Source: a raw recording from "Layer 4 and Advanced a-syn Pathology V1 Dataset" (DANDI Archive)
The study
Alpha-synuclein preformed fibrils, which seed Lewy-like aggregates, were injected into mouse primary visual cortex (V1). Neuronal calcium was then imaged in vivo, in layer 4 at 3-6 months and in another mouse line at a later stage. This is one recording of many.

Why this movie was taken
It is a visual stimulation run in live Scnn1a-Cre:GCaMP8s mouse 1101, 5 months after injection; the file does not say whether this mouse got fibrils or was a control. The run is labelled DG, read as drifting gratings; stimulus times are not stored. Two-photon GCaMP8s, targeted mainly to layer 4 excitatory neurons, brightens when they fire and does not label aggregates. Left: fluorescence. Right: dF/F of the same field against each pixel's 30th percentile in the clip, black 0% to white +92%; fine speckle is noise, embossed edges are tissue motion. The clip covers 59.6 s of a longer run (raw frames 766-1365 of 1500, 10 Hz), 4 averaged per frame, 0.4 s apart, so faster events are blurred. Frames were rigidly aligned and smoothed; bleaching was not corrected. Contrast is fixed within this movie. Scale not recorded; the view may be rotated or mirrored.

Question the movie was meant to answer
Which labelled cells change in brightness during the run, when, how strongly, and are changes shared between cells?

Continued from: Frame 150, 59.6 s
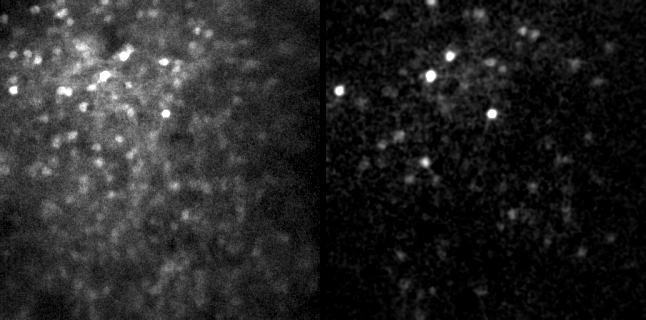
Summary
Visual and recurrent synaptic input makes these mainly layer 4 excitatory neurons spike; calcium entry brightens GCaMP8s in their somata, then clears. Activity stayed sparse and changed hands throughout. One dense-area neuron was strong at 0-4 s, and a small group fired together near 10 s. From about 16 to 25 s the imaging depth probably changed: roughly two in five steady somata dimmed together. Neurons newly strong then may partly be cells entering the plane, though their separate rises and falls favour firing. A larger group rose abruptly at 26.0 s; two dense-area neurons became strong by 28.4-28.8 s, one dipping near 33-34 s and strong again by 36.4 s. The broadest co-activation came at 36.8-37.2 s and waned over about 3 s. Smaller sets followed near 41, 45 and 50 s, upper-border pairs from about 52 s, and four strong neurons at 58.4-59.6 s. Field-wide swings of up to about 25% were probably mostly neuropil calcium: they grow with labelled fluorescence, and the extra brightness of steady somata follows them only about a third as strongly. Movement adds to some.

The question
Partly answered. Changing cells are clear: the initial dense-area neuron (0.0 s), the bright pair and far-side neuron (26.0 s), several dense-area neurons (36.4 s), the neuron above the lower-edge cluster (51.6 s, and again from 57.6 s) and four final neurons (59.6 s). The strongest reach the +92% display limit, so true peaks may be higher; many others rise modestly. Changes are shared by selective, partly overlapping groups, best supported at 26.0-26.8, 28.4-28.8 and 36.8-37.2 s, when somata hold or rise as the field falls. A diffuse, widely shared signal is added to these, so small rises in single cells are uncertain. Recruitment at 16-25 and near 43 s is complicated by depth changes. Without stimulus times or treatment, neither visual tuning nor a fibril effect can be judged.

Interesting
1. The field-wide signal partly follows a 4 s cycle. Its phase, counted from the start of each recording, agrees within about 0.6 s in this run and five others from four mice, so it is probably tied to the stimulus cycle. The rhythm explains only a small part of the swings here. In layer 2/3 of mouse V1, neuropil responds to gratings more reliably than neighbouring somata (PMC5519560). Confidence in the shared rhythm is moderate to high, and in a neuropil source moderate; recorded grating times and a blank-screen run would test both.

2. Some neurons appear to be reused. A central dense-area soma that is modestly raised at 0.0 s sits where one of the strongest is at 59.6 s, and one member of the pair raised at 26.0 s is strong again from 54 s. This could reflect repeated preferred gratings or recurrent ensembles. Reuse is moderately certain, its cause unknown; compare event times with grating orientation across the full run and with spontaneous activity.

3. Several neurons stay raised for seconds, including one from 8.4 to about 14.4 s. Sustained drive is likely, but slow calcium clearance, conceivably altered by pathology, is possible. Confidence in persistence is high, in mechanism low; combine cell-attached recording with calcium imaging in fibril and control mice.

